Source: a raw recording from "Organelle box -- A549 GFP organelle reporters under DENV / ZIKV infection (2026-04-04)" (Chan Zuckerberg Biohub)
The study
Live A549 human lung adenocarcinoma cells, each well carrying one GFP-tagged organelle marker (seven markers in all), were imaged in 3D every 6 h on a spinning-disk confocal under three conditions: uninfected, Dengue virus or Zika virus. For this marker there is one well per condition, with 8 uninfected, 8 Dengue and 9 Zika fields; fields of one well may overlap and are not independent replicates.

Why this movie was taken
It is one uninfected control field (well C1), for comparison with infected fields shown at the same scale, frame spacing and fixed contrast. Left panel: GFP-tagged NCLN, a marker for endoplasmic reticulum, as a maximum projection that may not span the whole cell depth; gamma 0.7, reduced in size, brightest parts can saturate. Right panel: label-free phase of the same field, one plane, reconstructed from brightfield. Scale 0.352 µm per pixel. Only 5 frames, at 0, 6, 12, 18 and 24 h after the first frame; cells can move, divide or detach unseen between frames. Virus was added to the infected wells a few hours before filming; no dose is given. Bleaching, drift and focus are uncorrected. The archive's machine-predicted nucleus and membrane channels are not shown.

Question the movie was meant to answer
Without virus, do the ER reporter's brightness and distribution, and the cells' number, shape and arrangement, change over 24 h, and if so how?

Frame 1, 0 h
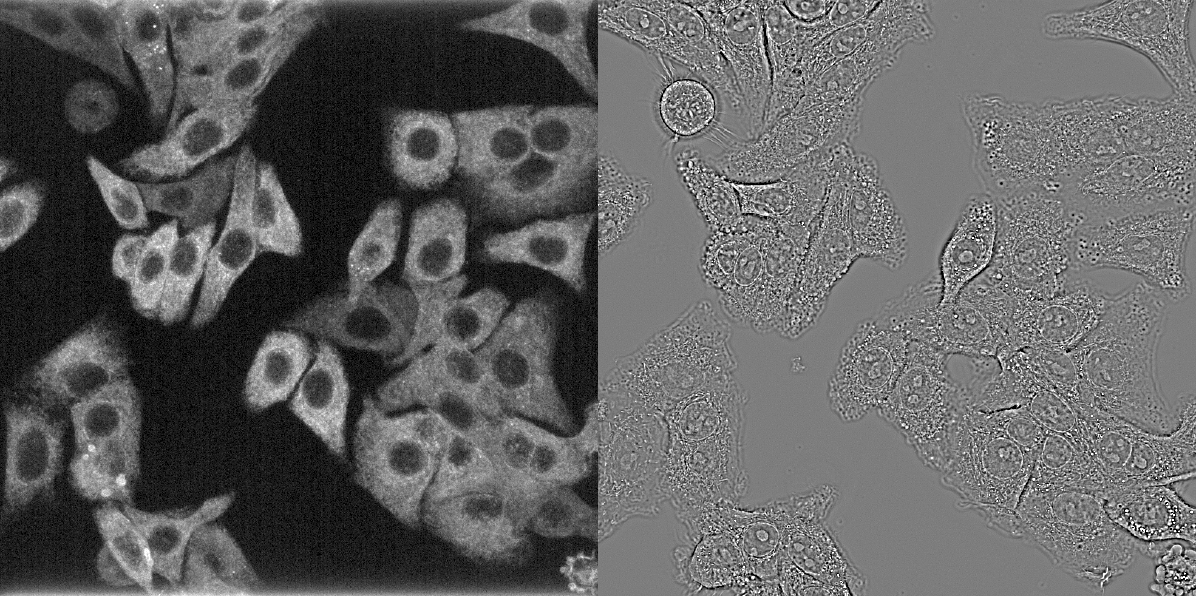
These A549 cells are lung epithelial cancer cells that grow as flat, adherent islands, and each carries GFP-tagged NCLN (nicalin), an ER membrane protein. Other work places nicalin in a complex with NOMO and TMEM147 that helps the translocon insert multi-spanning membrane proteins. Dengue and Zika viruses build their replication sites from ER membrane, so this uninfected field shows how far the ER and the cell population change through growth, movement and division alone.

The ER now looks ordinary. NCLN fills the cytoplasm and is excluded from the oval nuclei, with a faint rim around some of them, as expected where ER joins the nuclear envelope. It fades toward the spread margins, where cells are thin; individual tubules are not resolved. Neighbours differ in brightness, probably through both reporter level and cell thickness. One cell at lower left holds a few bright bodies, perhaps ER aggregates or lysosomal material, so such spots can occur without virus.

The islands are subconfluent, leaving room to spread and divide. A round cell near the upper island, tethered by thin retraction fibres, is probably in mitosis, though it could be detaching; its weak NCLN may mean it rises above the projected depth. A blebbed cell in the lower corner is probably dying.

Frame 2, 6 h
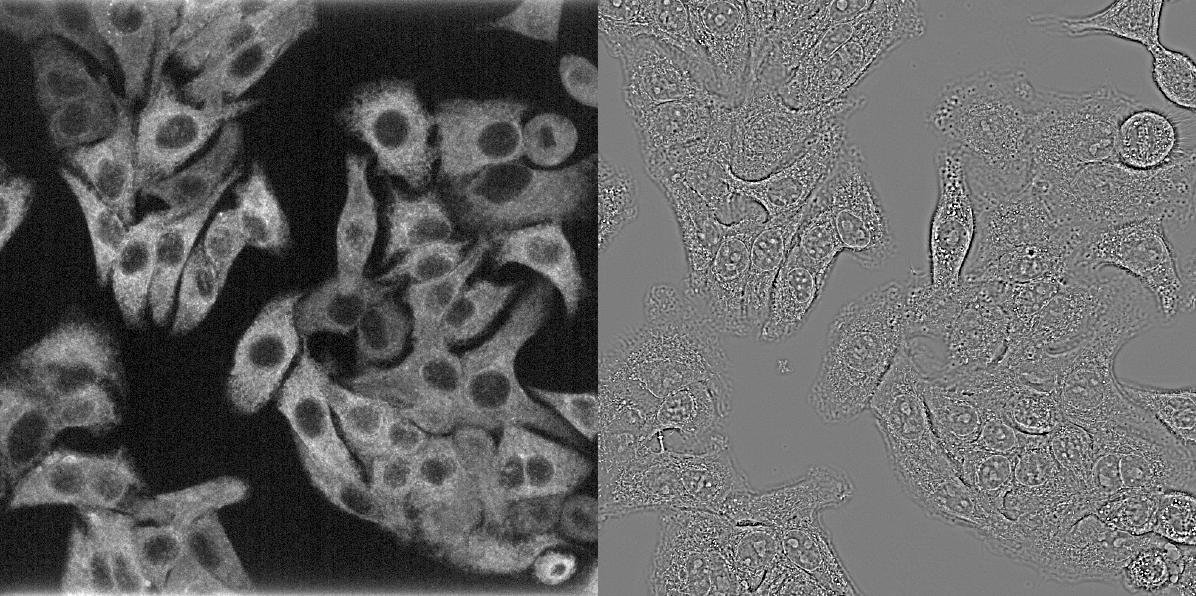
The cells are dividing and migrating while their ER stays ordinary. Where the round, weakly labelled cell sat by the upper island, two flat, equally dim neighbours now lie side by side. They are probably its daughters, which favours mitosis over detachment and suggests their dimness is partly low reporter level, not just rounding out of the projected depth. The single dim cell of the central island has likewise become two adjoining dim cells, probably another division. A second round cell has appeared at the upper right, its NCLN forming a ring around a dark, irregular centre where phase shows a chromosome-like band. It is probably in metaphase, when in other human cells ER is packed outside the spindle region (PMC9066052).

Cells at the island margins have spread and elongated into free space, and the upper groups have joined more closely, probably through lamellipodial crawling and renewed contacts. NCLN still surrounds dark nuclei at broadly similar brightness, so six hours of growth caused no general ER rearrangement. The large bright bodies at lower left have gone, leaving one small bright spot; clearance, dispersal or cell movement could explain that. A compact, intensely labelled cell in the lower right corner is probably dying, perhaps the blebbed one seen earlier.

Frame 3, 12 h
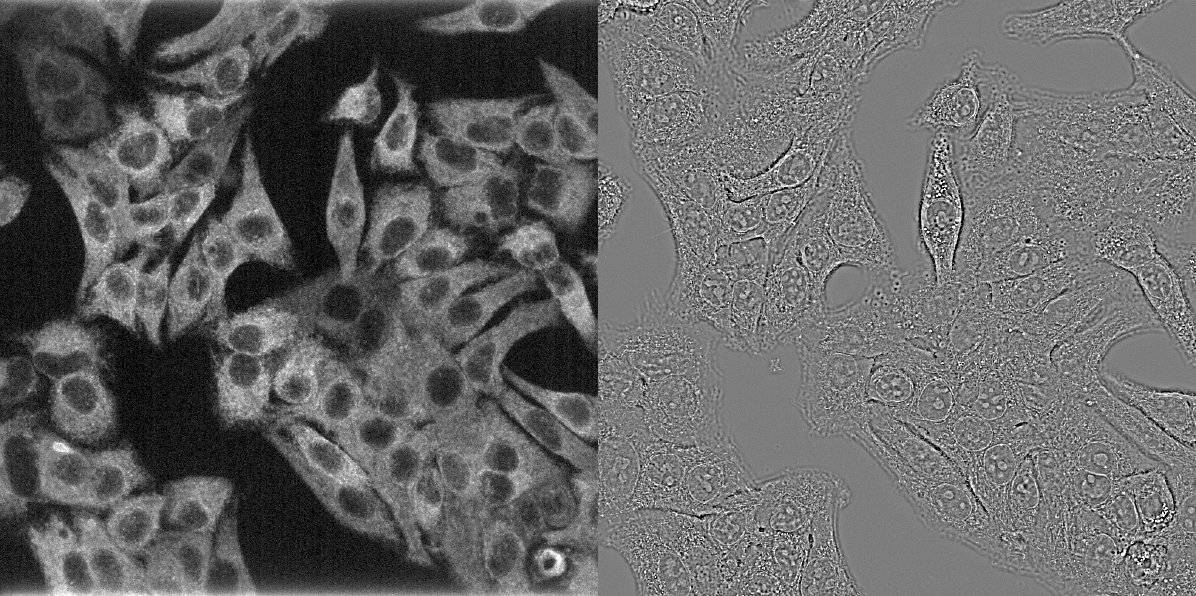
The cells keep dividing and closing gaps, while their ER is passed on without general rearrangement. The large cell at the left tip of the central island has given way to two neighbours with closely apposed nuclei, probably daughters. The bright cell at the upper-right group's free edge has likewise become two small bright cells. The round cell at upper right has been replaced by flat cells with ordinary perinuclear NCLN, consistent with completed mitosis and ER surrounding re-formed nuclei. Below them, the large flat cell has become two cells whose lobed nuclei face each other, probably recent daughters; one holds a separate round NCLN-free body about 4 µm across, perhaps a micronucleus from a missegregated chromosome.

The central and upper-left islands now meet around a rounded gap, probably through crawling and spreading as well as added cells. NCLN brightness remains broadly similar. In one upper-island cell, a bright line crosses the nucleus at both 6 and 12 h, probably a stable infolding of the ER-continuous nuclear envelope.

A larger bright body now marks the lower-left cell pair. The compact, bright cell at lower right persists as a ring, probably an uncleared dying cell.

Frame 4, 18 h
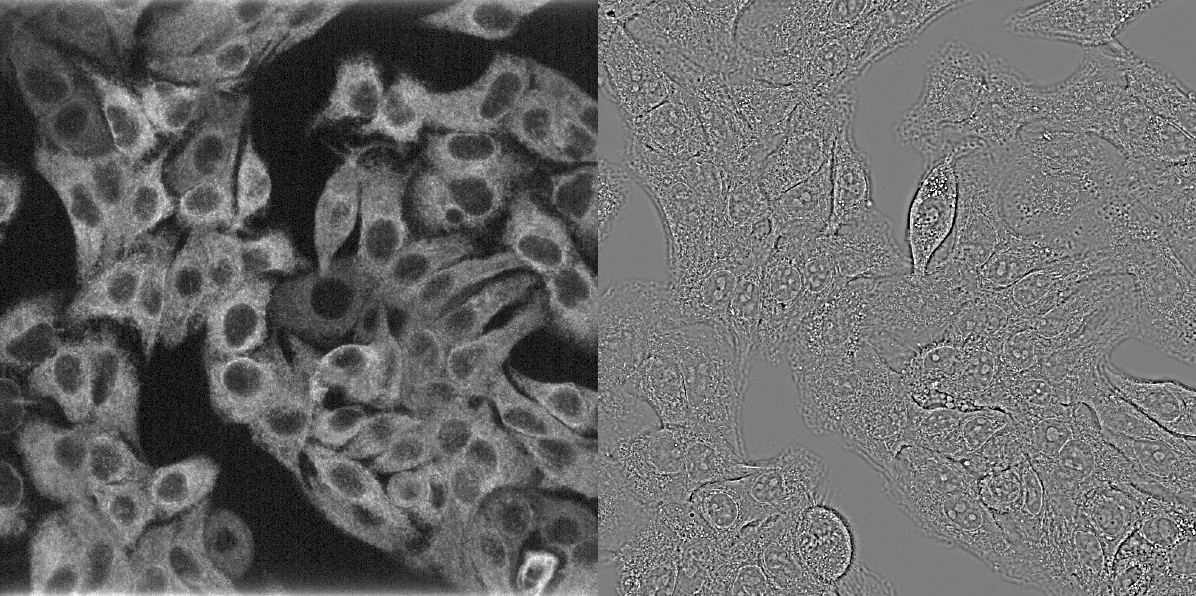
The islands are merging into a more continuous sheet, while the cells' ER keeps its ordinary layout. The rounded gap between the central and upper-left islands has closed, with cells from both sides now in contact, probably through crawling and spreading. The spindle-shaped cell beside it has become shorter and broader but still stands out in phase, so it probably remains thick and incompletely spread.

The likely daughters at the central island's left tip now have larger nuclear profiles, consistent with interphase growth and flattening. A round, weakly labelled cell has appeared beside the lower-left island, probably entering or in mitosis, although detachment is possible.

NCLN still surrounds dark nuclei, and the dim cell in the central island remains dim, suggesting persistent differences in reporter level. The intranuclear line remains faintly visible, supporting a stable envelope infolding. The lower-left bright body is not evident; it may have dispersed or left the projected depth. The compact, bright cell at lower right persists, still apparently uncleared.

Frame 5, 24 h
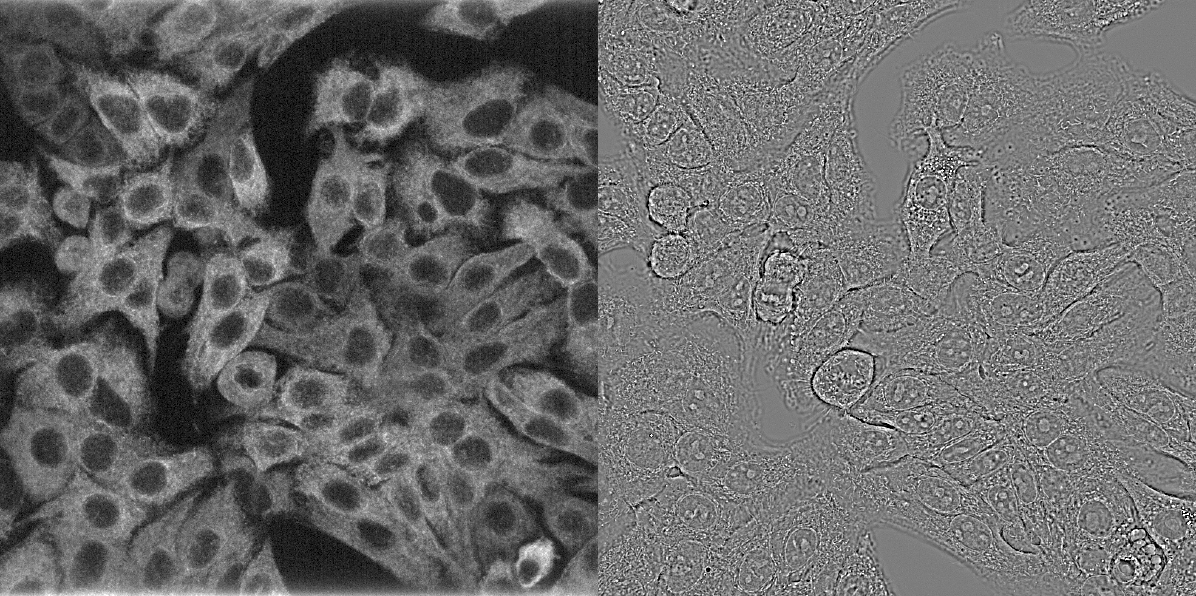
The cells are still proliferating and the islands are joining, with no general ER rearrangement by 24 h. Beside the narrowing cleft, a rounded cell has NCLN packed around a dark, irregular centre, probably condensed chromosomes in mitosis. Of two pairs of small, rounded cells nearby, one shows a chromatin-like bar in phase beside its cleavage plane, so it is probably in telophase; the other is probably newly divided. Their even, weak NCLN could reflect rounding above the projected depth.

At upper left, the two dim cells are now four smaller dim ones, probably a second division in this lineage, with low reporter level inherited. The round cell beside the lower-left island has been replaced by flat cells, favouring mitosis over detachment. That island now meets the central one below the cleft, probably through crawling, spreading and added cells. The central island's large dim cell has given way to smaller dim profiles, perhaps daughters.

Interphase cells keep NCLN around dark nuclei, about a tenth dimmer than at 0 h, which bleaching or focus could explain. The intranuclear line is no longer evident; the telophase pair lies near its earlier place, so its cell may have divided. The compact, bright cell at lower right remains. Thus, in this uninfected field, crowding and mitotic rounding change local NCLN without general ER remodelling.

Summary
NCLN-GFP labels the ER of these adherent A549 cells, filling the cytoplasm and sparing the nuclei; the ER joins the nuclear envelope, which shows as a faint rim in some cells. At 0 h the cells formed separate islands, with one round, weakly labelled cell tethered by retraction fibres. By 6 h two flat, dim neighbours occupied its place, probably its daughters, and another round cell showed NCLN around a dark, irregular centre, as expected when ER is excluded from condensed chromosomes. By 12 h flat cells with ordinary perinuclear ER had replaced it, several other cells had become pairs, and the central and upper-left islands touched around a gap. That gap had closed by 18 h, while a new round cell stood beside the lower-left island. By 24 h the islands had largely merged, leaving clefts, and several round or paired cells were probably dividing. Division, spreading and migration probably built this sheet together. A compact bright cell at lower right, probably dying, persisted from 6 to 24 h.

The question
The movie answers partly. Without virus, NCLN keeps its distribution: all five frames show cytoplasmic ER around dark nuclei, with differences between neighbours. Its brightness in cells drifts down slightly, by about a tenth over 24 h. Two other control fields of this well also fade, so bleaching, focus or thickness changes are as likely as less reporter. Local exceptions are rounded cells (0, 6, 18, 24 h), bright bodies at lower left (large at 0 and 12 h, small at 6 h) and the probable dying cell. Visible nuclei rise from roughly 50 to nearly 90, and cells cover about 74% of the field at 0 h and 95% at 24 h, turning separate islands into a nearly continuous sheet. Shapes vary from spread to spindle throughout. Counts are approximate, bleaching and focus are uncorrected, and cells cross the field edge. One field from one well cannot establish the normal range, nor any difference from infected cells.

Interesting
1. *Inherited reporter level.* At upper left, one dim round cell at 0 h is followed by two dim cells from 6 to 18 h and four at 24 h. They may be a lineage with low NCLN-GFP expression that divided twice, giving a cell cycle between 12 and 24 h. Confidence is moderate, because cells were not tracked between frames. Test with frequent imaging, a nuclear label and per-cell integrated GFP.

2. *A small NCLN-free body beside a nucleus.* A cell in the upper-right group carries a round body, as dark as its nucleus, at 12, 18 and 24 h. It was not seen at 6 h and appears in one of two probable new daughters, then widens from about 4 to 6 µm. That timing favours a micronucleus from missegregated chromosomes over a vacuole or lipid droplet. Confidence in its identity is low to moderate. Test with DNA, lamin and lipid stains.

3. *Slow clearance of a dying cell.* The lower-right cell stays compact and intensely labelled for 18 h, and may be the blebbed cell seen at 0 h. Neighbours may engulf such remains slowly, or it may be alive but abnormal. Confidence is moderate for death, low for cause. Test with annexin V, a caspase reporter and membrane-impermeant dye, and membrane-labelled neighbours to detect engulfment.

